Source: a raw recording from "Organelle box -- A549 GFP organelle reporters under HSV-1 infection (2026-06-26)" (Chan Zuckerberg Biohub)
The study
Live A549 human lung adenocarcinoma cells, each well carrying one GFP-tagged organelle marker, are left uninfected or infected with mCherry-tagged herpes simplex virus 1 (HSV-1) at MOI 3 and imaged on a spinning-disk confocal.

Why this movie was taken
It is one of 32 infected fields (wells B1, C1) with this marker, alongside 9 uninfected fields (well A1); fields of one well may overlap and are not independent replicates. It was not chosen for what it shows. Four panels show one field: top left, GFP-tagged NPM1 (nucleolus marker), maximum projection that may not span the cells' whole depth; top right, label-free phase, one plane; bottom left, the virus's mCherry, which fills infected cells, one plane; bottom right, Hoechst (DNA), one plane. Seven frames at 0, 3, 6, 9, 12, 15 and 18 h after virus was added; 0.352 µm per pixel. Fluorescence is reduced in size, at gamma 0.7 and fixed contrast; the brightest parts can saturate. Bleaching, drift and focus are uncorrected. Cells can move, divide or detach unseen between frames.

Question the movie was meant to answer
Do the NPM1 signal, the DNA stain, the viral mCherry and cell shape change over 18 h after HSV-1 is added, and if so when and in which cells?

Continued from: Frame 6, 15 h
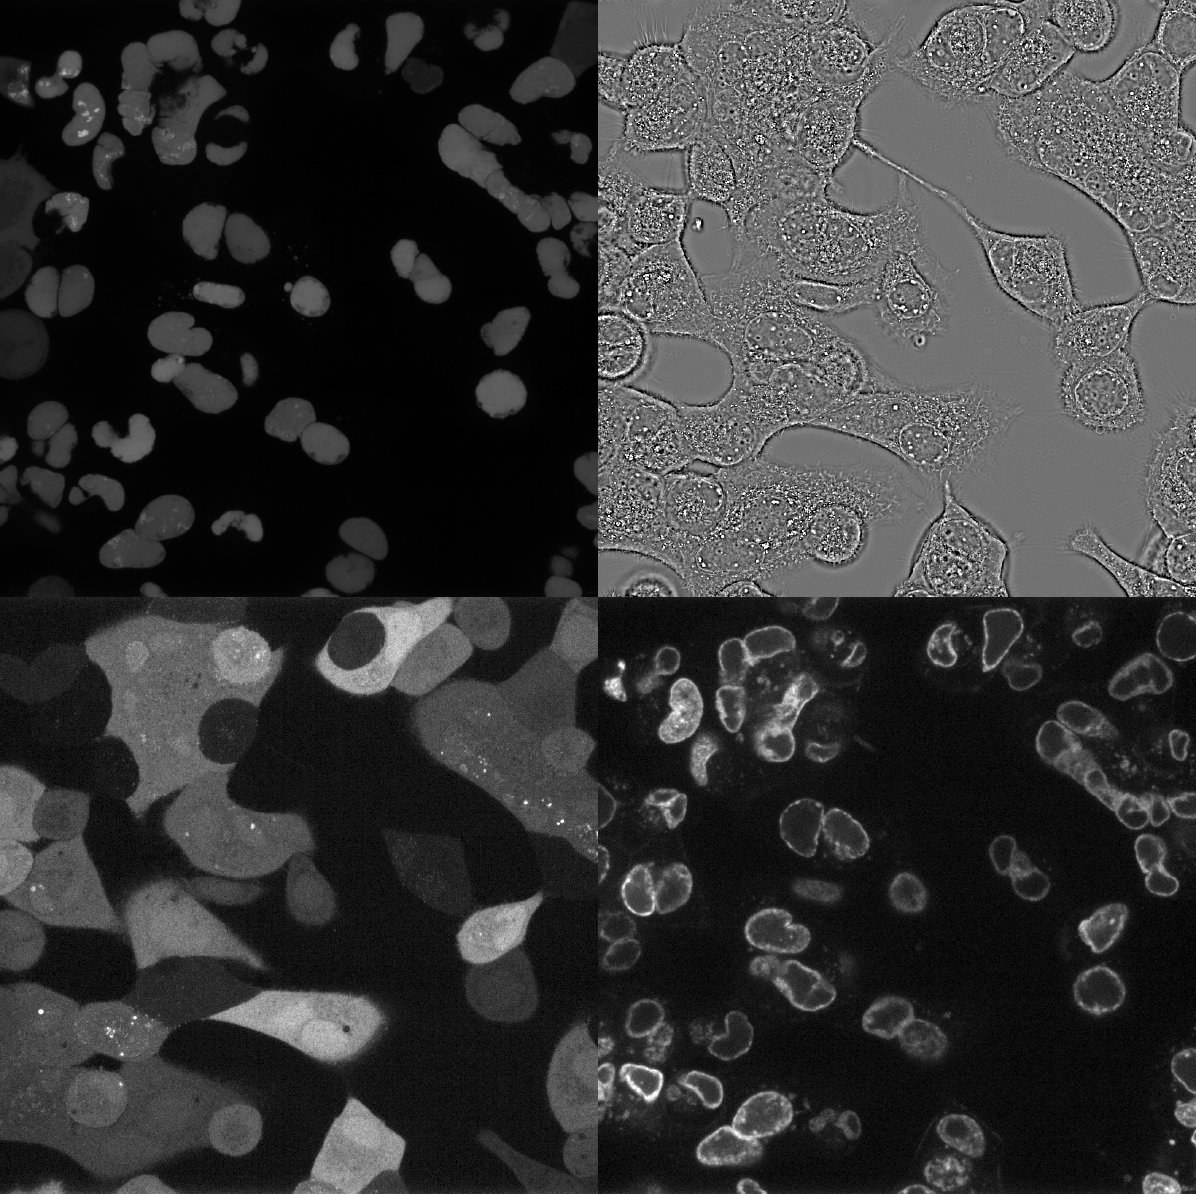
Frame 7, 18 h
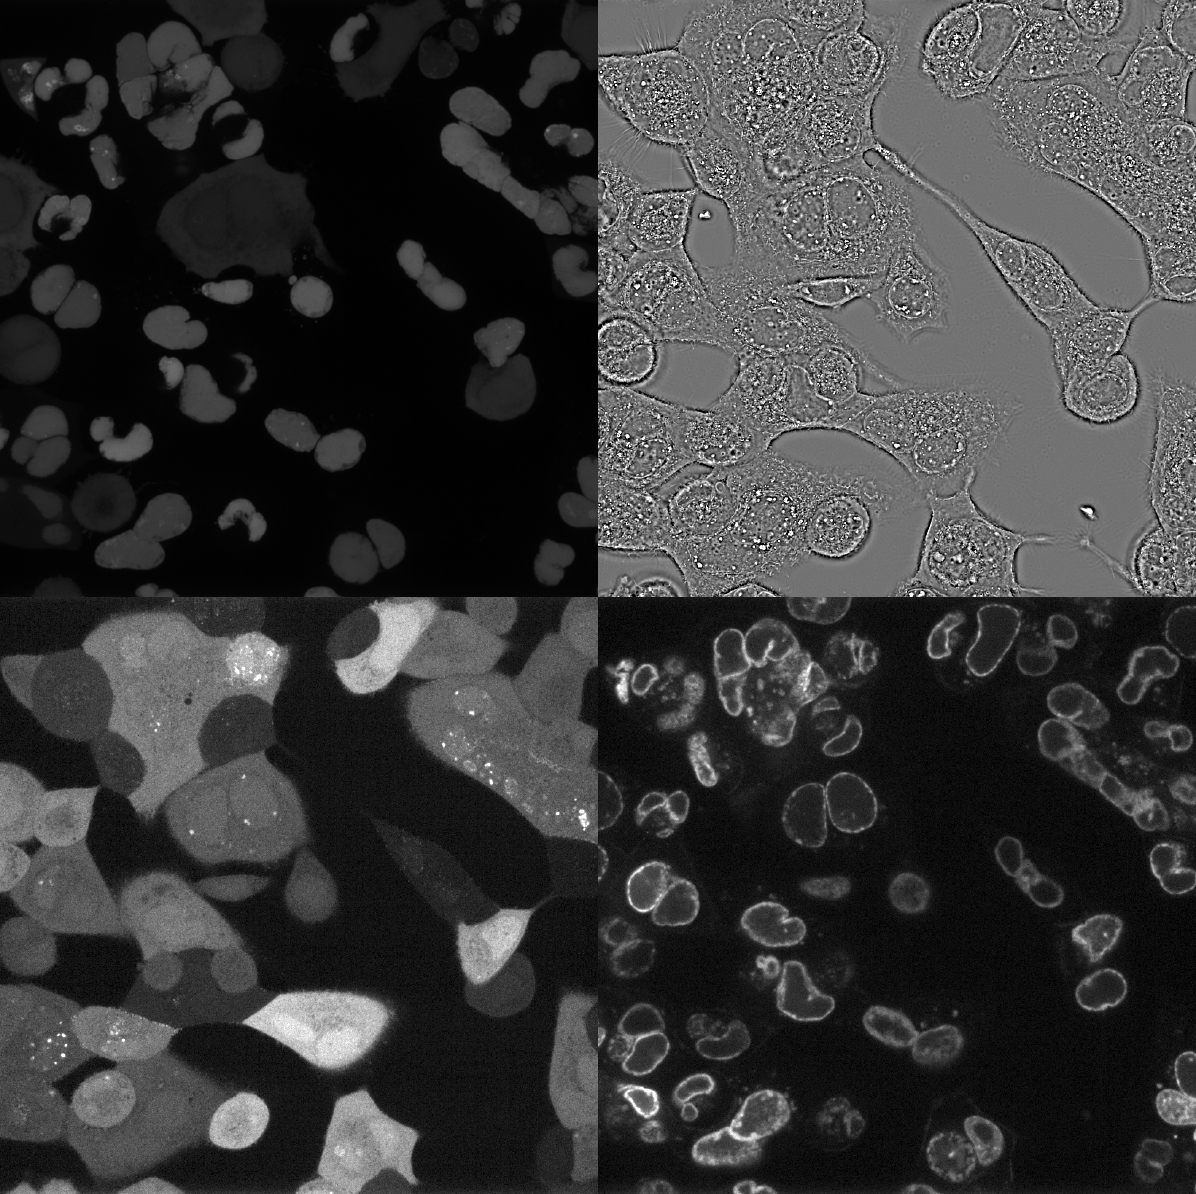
Nuclear retention of NPM1 is now failing in more cells, about ten against four at 15 h. In the paired-nuclei cell above centre, the upper-middle cell and the round cell at lower right, NPM1 was nuclear at 15 h and now spreads dimly through the cell, while smooth DNA rims persist. This supports leaking nuclear envelopes rather than mitotic breakdown. In the round cell, the total NPM1 signal is nearly unchanged, so dilution into the cytoplasm accounts for most of the dimming. Leakage does not track reporter level: the lower-right cell is only weakly mCherry-positive and the upper-middle cell is among the brightest, yet the equally bright cell below centre still holds NPM1 in both nuclei. Timing of infection or individual cell damage may matter more.

The upper-left holdout has now rounded and become weakly mCherry-positive. Its nucleus is curved, with clumped DNA and NPM1 in fragments, so infection has probably reached it late. mCherry puncta have multiplied in several cells, possibly as aggregates or vesicles. At lower right, a thin cell has withdrawn, leaving fibres. Clustered nuclei within evenly labelled upper sheets suggest fusion, but overlap remains possible.

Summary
NPM1 gathers in nucleoli where ribosomes are assembled, and its location reports nucleolar integrity while HSV-1 takes over the nucleus. At 0 h most A549 nuclei held nucleoli, though some were already diffuse, several were misshapen and one cell had NPM1 in its cytoplasm. By 3 h many nucleoli had loosened, before any detectable mCherry. At 6 h viral expression appeared in a few cells, and many nuclei held DNA as a rim around a dim interior, probably because replication compartments had pushed chromatin outward. By 9 h nearly half the nuclei lay in mCherry-positive cells, where NPM1 was mostly nucleoplasmic; cells had retracted, and some had apparently fused. From 12 to 15 h most remaining nucleoli faded as mCherry reached nearly every cell. NPM1 filled one infected cell at 12 h, about four at 15 h and about ten at 18 h, around persisting DNA rims where these could be seen, suggesting leaking nuclear envelopes. Most cells remained attached at 18 h, many rounded or clustered. Infection thus progressed asynchronously, from nuclear reorganisation to loss of nuclear retention.

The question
All four change, so the movie largely answers it. mCherry is first clear at 6 h in few cells, covers about half the nuclei at 9 h, nine in ten at 12 h and virtually all by 15 h. DNA rims are evident at 6 h and common by 9–15 h, sometimes before mCherry; blur at 0 h limits their onset. Nucleoli loosen at 3 h and are mostly dispersed by 15 h; at 9 h they persist in 12 of 31 positive but 30 of 36 negative nuclei. Cell-free area grows from about 2% to 6% at 6 h, 18% at 9 h and 25% at 12 h, then levels off. Two uninfected fields keep nucleoli in over 90% of nuclei at 18 h, hold nucleoplasmic NPM1 nearly steady and close their gaps, so bleaching or culture alone cannot explain these changes. Two other infected fields, one from another well, follow the same course. The uninfected fields come from one well, and three-hour gaps make tracking uncertain.

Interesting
First, chromatin rearrangement can precede detectable mCherry: the round lower-right nucleus was hollow at 9 h but weakly positive only at 12 h, and many mCherry-negative nuclei were already rimmed at 6 h. Reporter delay or weak expression could explain this. I am fairly confident of the order. Staining ICP4 or ICP8, or blocking viral DNA synthesis, would test it.

Second, NPM1 escapes nuclei whose DNA rims persist, and escape does not track mCherry: at 18 h both a weakly positive cell and one of the brightest leak, while an equally bright cell keeps NPM1 nuclear. Envelope rupture or altered nuclear transport could cause this. Whole-cell NPM1 alone is not specific, since uninfected fields also contain such cells, many of them dividing; the change within tracked, mCherry-positive cells is clear, its mechanism uncertain. A lamina marker plus an NLS-tagged reporter, imaged every few minutes, would separate them.

Third, cells probably fuse from 9 h: in two places, nuclei from separate cells at 6 h share one evenly labelled cell at 9 h. Confidence is moderate there and lower for the later sheets, where rounded cells of different mCherry level sit against or inside them and could be engulfed or overlapping. Mixing differently dyed cells and imaging membranes in depth would distinguish these.

